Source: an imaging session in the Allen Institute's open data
# Strong gratings turn down most inhibitory cells in a column of mouse visual cortex

A stronger stimulus is usually expected to drive inhibitory cells harder. In the upper third of a millimetre of this mouse's primary visual cortex, the opposite happened. Of 551 inhibitory neurons, 479 grew less active as a drifting grating gained contrast. Most were busier in front of a blank grey screen than in front of bold moving stripes.

That behaviour is well known in one class of interneuron, the VIP cell. Here it ran through a population labelled without regard to class, at every depth. The cells that strong gratings did excite were few. One small group answered slow gratings, another answered fast gratings from a narrow band of depth, and a third joined in about a second late. Near the surface, a further group faded almost to baseline during sustained running.

## The circuit and the experiment

Cortical inhibition comes from several families of cells. Parvalbumin (PV) cells inhibit the cell bodies of excitatory neurons and broadly follow local activity. Somatostatin (SST) cells inhibit dendrites and other interneurons, and respond well to large stimuli. VIP cells mainly inhibit SST cells and are inhibited by them in turn. Neurogliaform cells and their relatives, common in layer 1, supply slower, more diffuse inhibition.

In this mouse, a female of four and a half months, the calcium indicator jGCaMP8s was targeted to all inhibitory families. Eight planes, each 400 µm across, were imaged about 9.5 times a second at depths from 44 to 322 µm, from layer 1 to roughly the bottom of layer 2/3. The families cannot be told apart in the images, so every cell-type assignment below is a guess. Excitatory cells were not recorded.

The session comes from a study of learning, but the mouse had no task that day. It watched 1,092 gratings, each shown for two seconds with one second of grey between them, drifting in eight directions. In two blocks contrast varied from 5% to 80% at a drift rate of one cycle per second (1 Hz). In two others contrast stayed at 80% and the rate varied from 1 to 15 Hz. Six blank minutes, presumably the same grey, divided the hour. The mouse ran for 42% of the time, in bouts lasting minutes.

The logged stimulus times were 20 seconds early and were realigned to the neural responses, which leaves latencies uncertain by about 0.1 s. The conditions were logged only as numbers. Their order was inferred from the responses, and is assumed for the three fastest rates.

Activity is given in points. One point is a 1% rise in fluorescence above a cell's baseline (1% ΔF/F). Zero does not necessarily mean no spikes.

## Contrast suppresses nearly nine cells in ten

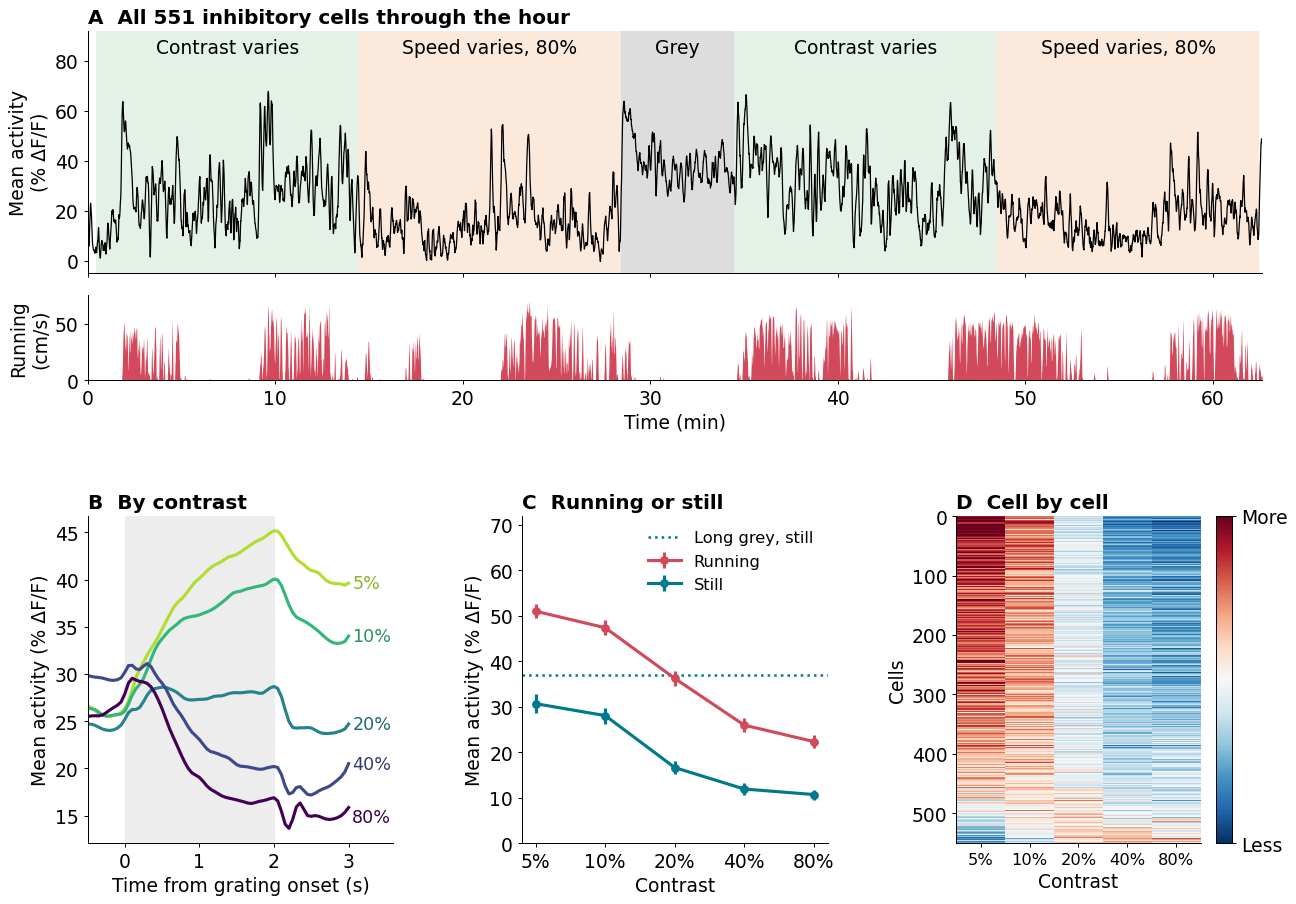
The population was more active during the grey interlude than in the high-contrast blocks (panel A). Within the contrast blocks, mean activity in the grating's final second fell from 43 points at 5% contrast through 38, 28 and 21 to 17 points at 80% (panel B). Activity declined significantly with contrast in 87% of cells and rose in 7%. The suppressed share was between 76% and 94% at every depth. Of 471 cells suppressed in the first contrast block, 460 were suppressed again half an hour later. Panel D shows that second block, with the cells ranked by the first.

This was true suppression, more than a preference for faint patterns. With the mouse still, the population held 37 points on the long grey screen, 28 on blank trials when a grating was simply left out, and 10 under a slow 80% grating. In all, 82% of cells were more active on grey. The faintest gratings added only about 6 points to the level on blank trials, so much of their rise in panel B is recovery from earlier gratings.

The mouse itself reacted to contrast. Running at about 40 cm/s in the contrast blocks, it slowed by 17 cm/s when an 80% grating appeared and not at all for a 5% one. The same 80% grating caused no average slowing in the blocks where every grating was strong. Braking does not explain the suppression, because 477 cells showed it when the mouse was standing still. Running lifted the whole curve by 12 to 20 points and left it falling (panel C).

Gratings can also dim fluorescence by changing blood flow (Yogesh and colleagues, eLife, 2025), and the tissue between the cells did dim by 11% from the lowest to the highest contrast. Yet 442 cells stayed suppressed with that background fully subtracted, and 376 dimmed proportionally more than their surroundings. Under fast gratings the decline began within about 0.2 s, too early for a vascular effect. Blood may add to the size of the drop, but is unlikely to be its cause.

Earlier work with similar gratings found that VIP cells respond at low contrast and are suppressed at high contrast, while SST cells respond at high contrast (Millman and colleagues, eLife, 2020). VIP cells are a minority of interneurons and can hardly make up 87% of this sample. A survey of molecularly identified interneurons, using different stimuli, found most families predominantly excited by gratings (Bugeon and colleagues, Nature, 2022). The breadth of suppression here is therefore unusual, even allowing that imaging may favour some families over others.

## The obvious suppressors are quiet when suppression is deepest

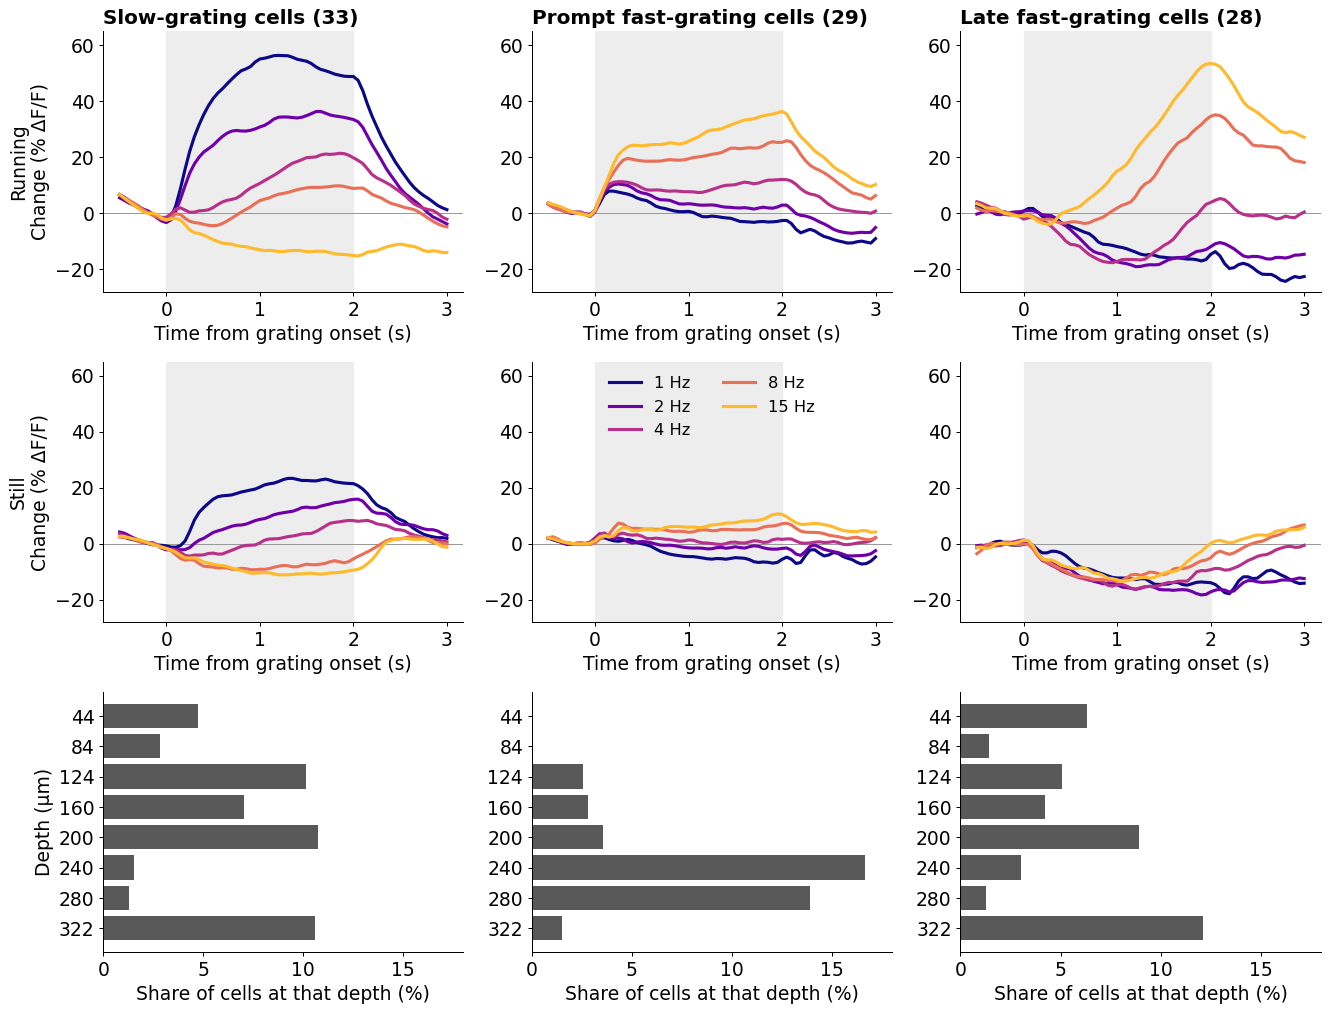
Only 41 cells grew more active with contrast, and 33 of them preferred slow drift (left column). These slow-grating cells were nearly inactive on grey while the mouse was still, at 1 point. During running they reached half their response in about 0.2 s at 80% contrast and 0.6 s at 5%. Running tripled their response to strong gratings, from 14 to 43 points, and 32 of the 33 showed a gain. They resemble SST cells, whose responses to large stimuli are known to grow with locomotion (Dipoppa and colleagues, Neuron, 2018).

It would be natural to conclude that these cells silence the rest, but they cannot be the whole cause. Their activity fell from 55 points at 1 Hz to 6 points at 15 Hz. That should have released the other cells, but the population sank further, from 20 points to below 8. With the mouse still, gratings at 8 and 15 Hz suppressed 500 cells and excited only 17 in their final second. Across repeats of the same grating, the slow-grating and suppressed cells were barely correlated (about +0.1), though shared arousal could mask an opposing influence.

One guess is loss of excitation. Mouse visual cortex behaves as a network in which strong recurrent excitation is held in check by inhibition (Sanzeni and colleagues, eLife, 2020). In such a network, a large stimulus can lower excitatory and inhibitory firing together, and Millman and colleagues found that layer 2/3 excitatory cells responded more to low contrast than to high. Most of these interneurons may simply be following their neighbours down. Alternatively, the prompt cells described next, or cells below the imaged volume, may take over the inhibition at fast rates.

## Fast gratings recruit a prompt deep group and a late scattered one

Fifty-seven cells both preferred fast drift and were excited by it during running. They differed sharply in timing.

Twenty-nine prompt cells reached half their response in about 0.2 s (middle column). Twenty-two of them lay at 240 or 280 µm, where they made up 15% of inhibitory cells, against under 2% elsewhere. None lay in the two shallowest planes. Most were broadly tuned for direction. Their response to 8 and 15 Hz gratings was 28 points during running and 7 points at rest. Speed, broad tuning and depth would fit PV cells fed by a pathway that favours rapid change, although at 1 Hz about 20 of them were suppressed by contrast. Only two slow-grating cells lay at these depths, so slow and fast motion may recruit inhibition at different levels of the column.

The other 28 cells did almost nothing for the first half second (right column). They then climbed until the grating ended, reaching half their response only after about 1.35 s. They were scattered through all eight planes. At 8 and 15 Hz they had gained 35 points by the last half second during running, but were 7 points below their starting level when the mouse was still. The delay was a stable property: cells picked out in one block had half-rise times of 1.2 to 1.4 s in the other block, against 0.2 s for the prompt cells. The late cells are the extreme of a wider tendency, since about 140 others made a weaker late upturn during running.

The late climb was not a response to braking. It reached 31 points on trials when the mouse kept its pace, and slow gratings did not evoke it even when the mouse braked. Twenty-two of the 28 cells belonged to the contrast-suppressed majority. One guess is that fast motion gives them both suppression and a slowly building excitation, and that running lets the excitation win. That excitation could be a surge of arousal, which was not measured.

## Suppression by fast gratings is deepest but lifts fastest

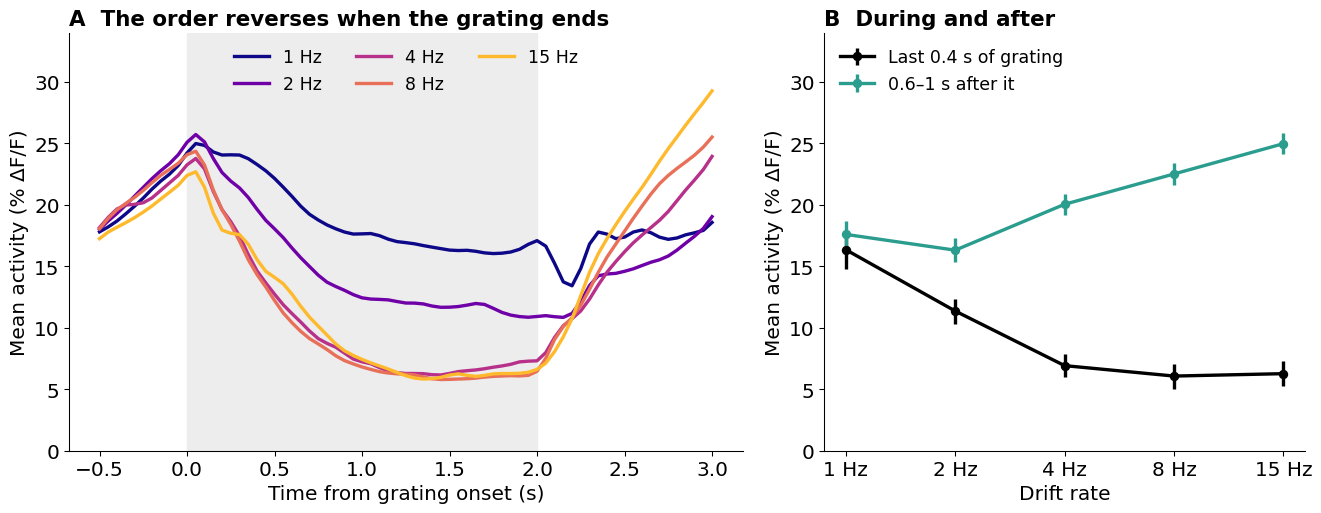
When a grating ended, the ranking of the drift rates reversed in the 479 suppressed cells. At the end of a 1 Hz grating they stood at 16 points, and 0.6 to 1 s later they had barely moved, at 18. A 15 Hz grating pushed them down to 6 points, yet after the same interval they had reached 25. Across the whole population, 321 cells were more active after faster gratings and 61 were less active. The reversal appeared in both blocks and in the motionless mouse.

A sluggish indicator could delay recovery, but could not make the lower trace overtake the higher one. Spiking inferred from the calcium signal was about twice as high just after 15 Hz gratings as after 1 Hz gratings. On the few occasions when the next grating was left out, the cells levelled off within two to three seconds with no clear overshoot. For most cells, then, this looks like a return to the grey-screen level. Only about 20 cells gave a separate brief burst, peaking about a third of a second after a strong slow grating ended.

Slow and fast motion seem to suppress the circuit in different ways. Fast gratings impose a deep suppression that releases at once. Slow gratings leave something behind that outlasts the one-second gap. Candidates are slow inhibition from the slow-grating cells, adaptation of the excitatory input, or an afterimage in the retina. In any case, the gap between gratings is no neutral baseline for these cells.

## Orientation biases the population, and repetition weakens suppression

Four alternate directions, horizontal and vertical if the numbering follows the usual convention, left the population 5 points more active than the four obliques did. This bias appeared in all four blocks. It was significant in 403 cells, and only 18 showed the reverse. It was 7 points at 1 Hz and undetectable at 8 and 15 Hz. It did not depend on suppression: at 5% contrast the favoured orientations lifted the population 10 points above blank trials, while the obliques added nothing.

The slow-grating cells shared the bias, at 7 points, so their inhibition is unlikely to create it. A shared excitatory input that favours horizontal and vertical contours fits better. The preference for faint front-to-back motion reported in VIP cells was weak in this mixed population: a few dozen cells favoured the presumed front-to-back direction and fewer its opposite, and the population mean did not differ.

The previous grating also mattered. When an orientation came twice in a row, the suppressed cells were 3 to 5 points more active the second time, in both kinds of block. Their inferred spiking was higher too. The gain was 6 points during running and small or absent at rest. During running the slow-grating cells moved the opposite way, losing 6 points on a repeat. Part of the suppression therefore probably comes from an orientation-tuned source that adapts over seconds, and here the slow-grating cells do fit.

A larger effect of history proved less meaningful. During a faint grating the suppressed cells reached 48 points if the previous grating had been faint, and 38 if it had been strong. Their inferred spiking differed during the gap, but no longer by the second half of the new grating. Much of this apparent memory is probably slowly changing calcium within the cells.

## Cells near the surface come on when the mouse settles

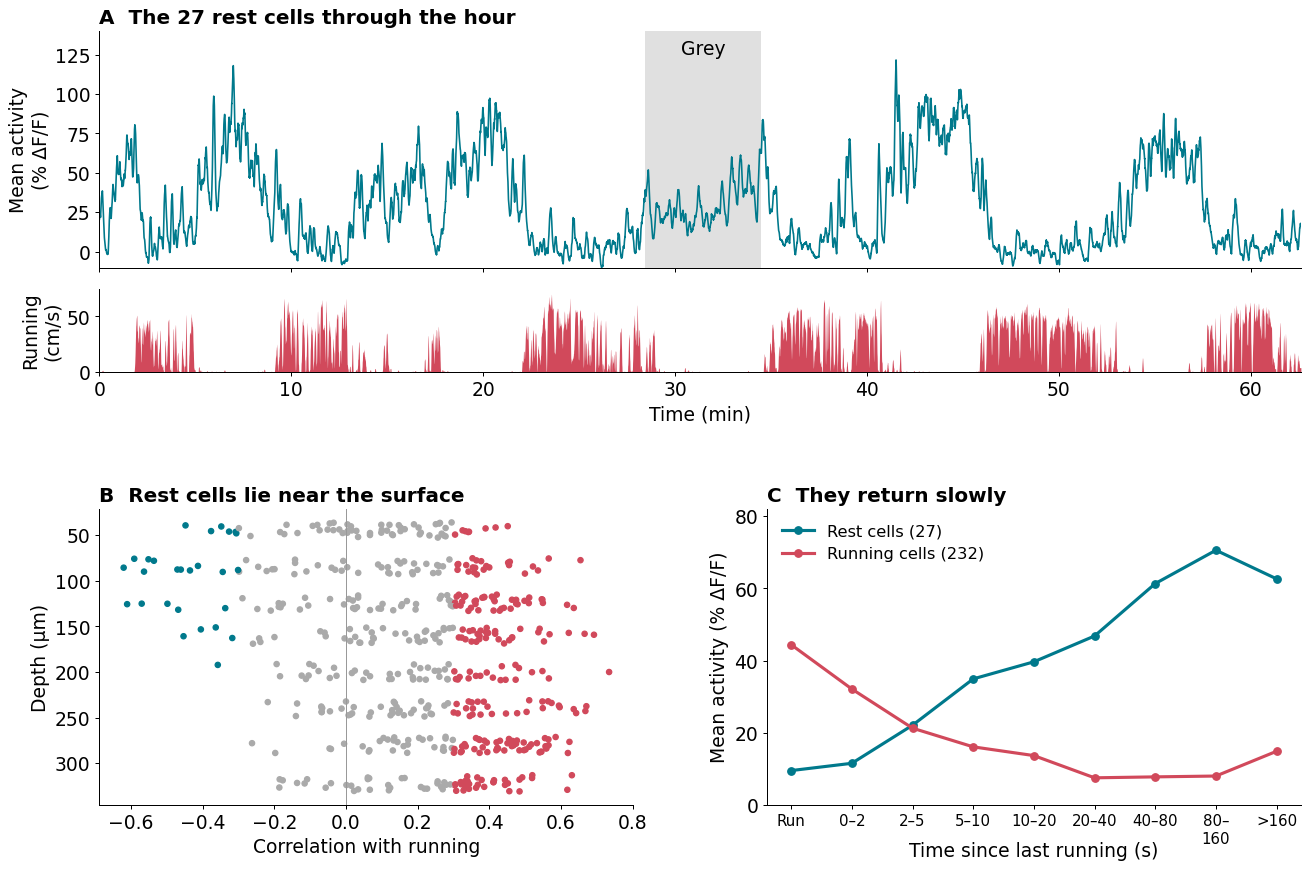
Running raised activity in much of the population, and 232 cells had a correlation with running above 0.3 during the grating blocks. Twenty-seven cells did the opposite, with correlations below −0.3. These rest cells averaged 52 points when the mouse was still and 9 when it ran (panel A). They were almost confined to the upper planes: 26 of the 284 cells at 160 µm or shallower, against 1 of the 267 deeper cells (panel B). They form the tail of a continuous distribution, but a stable one. All 19 cells that met the criterion in the first half hour met it again in the second.

Their return after running was slow (panel C). They stood at 12 points in the first two seconds of stillness, 35 after five to ten seconds, and 71 after about two minutes. The time constant was 20 to 30 s, although the five long rests varied widely. Cells excited by running lost half their activity within five seconds. The rest cells were also slow to switch off: across seven bouts they averaged about 45 points for the first ten seconds of running and took about half a minute to fade. Movement of the brain out of focus is an unlikely explanation, since it should follow starts and stops promptly, and the tissue around the rest cells did not darken.

Stillness alone was not enough. After the first half minute of the long grey screen the mouse hardly moved, yet the rest cells reached only 33 points, half their level in comparably long rests among gratings. Either they need recent visual input, or the mouse stayed alert during that one interlude. Alertness could also account for part of the population's high activity on grey.

Bugeon and colleagues found that putative PV basket cells, a layer 1 type of VIP cell and one neurogliaform subtype are among the interneurons more active at rest than during running. They linked such preferences to inhibitory receptors for acetylcholine. The last two types best fit the shallow depth here, and a slow fall in arousal-related transmitters would fit the slow return. If so, inhibition near the surface passes from one set of cells to another over the first minute of rest.

## Two extreme cells

One rest cell, at 44 µm, combined these dependencies in extreme form. With the mouse still, it averaged 289 points during 5% gratings, 82 during 80% gratings, and only 5 on the long grey screen. During running, the same faint gratings yielded about 40 points. Yet it needed no pattern on the screen: at rest it averaged 175 points when a grating was left out. Faint gratings added to activity that was already high, so its silence on the long grey screen probably reflects brain state or the lack of recent stimulation.

A cell at 240 µm instead followed the blocks. It averaged 5 points through the high-contrast blocks and 120 on the long grey screen. When the gratings stopped, and the mouse briefly ran, it took six to ten seconds to get halfway and was still climbing after 40 seconds, long after the population had peaked. It may integrate contrast over many stimuli, though very slow calcium handling could look the same.

## What this session suggests

In this one column of one mouse, most visible inhibitory cells were active on a blank screen. Contrast and speed turned them down, while running turned many of them up. Sustained excitation by strong gratings fell to small groups, divided by drift rate and depth and much strengthened by running. Fewer active interneurons need not mean weaker inhibition relative to excitation, because the excitatory cells may have fallen further. Recording both populations together would help show whether strong gratings quiet these interneurons by withdrawing their excitatory drive, or whether the few excited cells inhibit them directly.

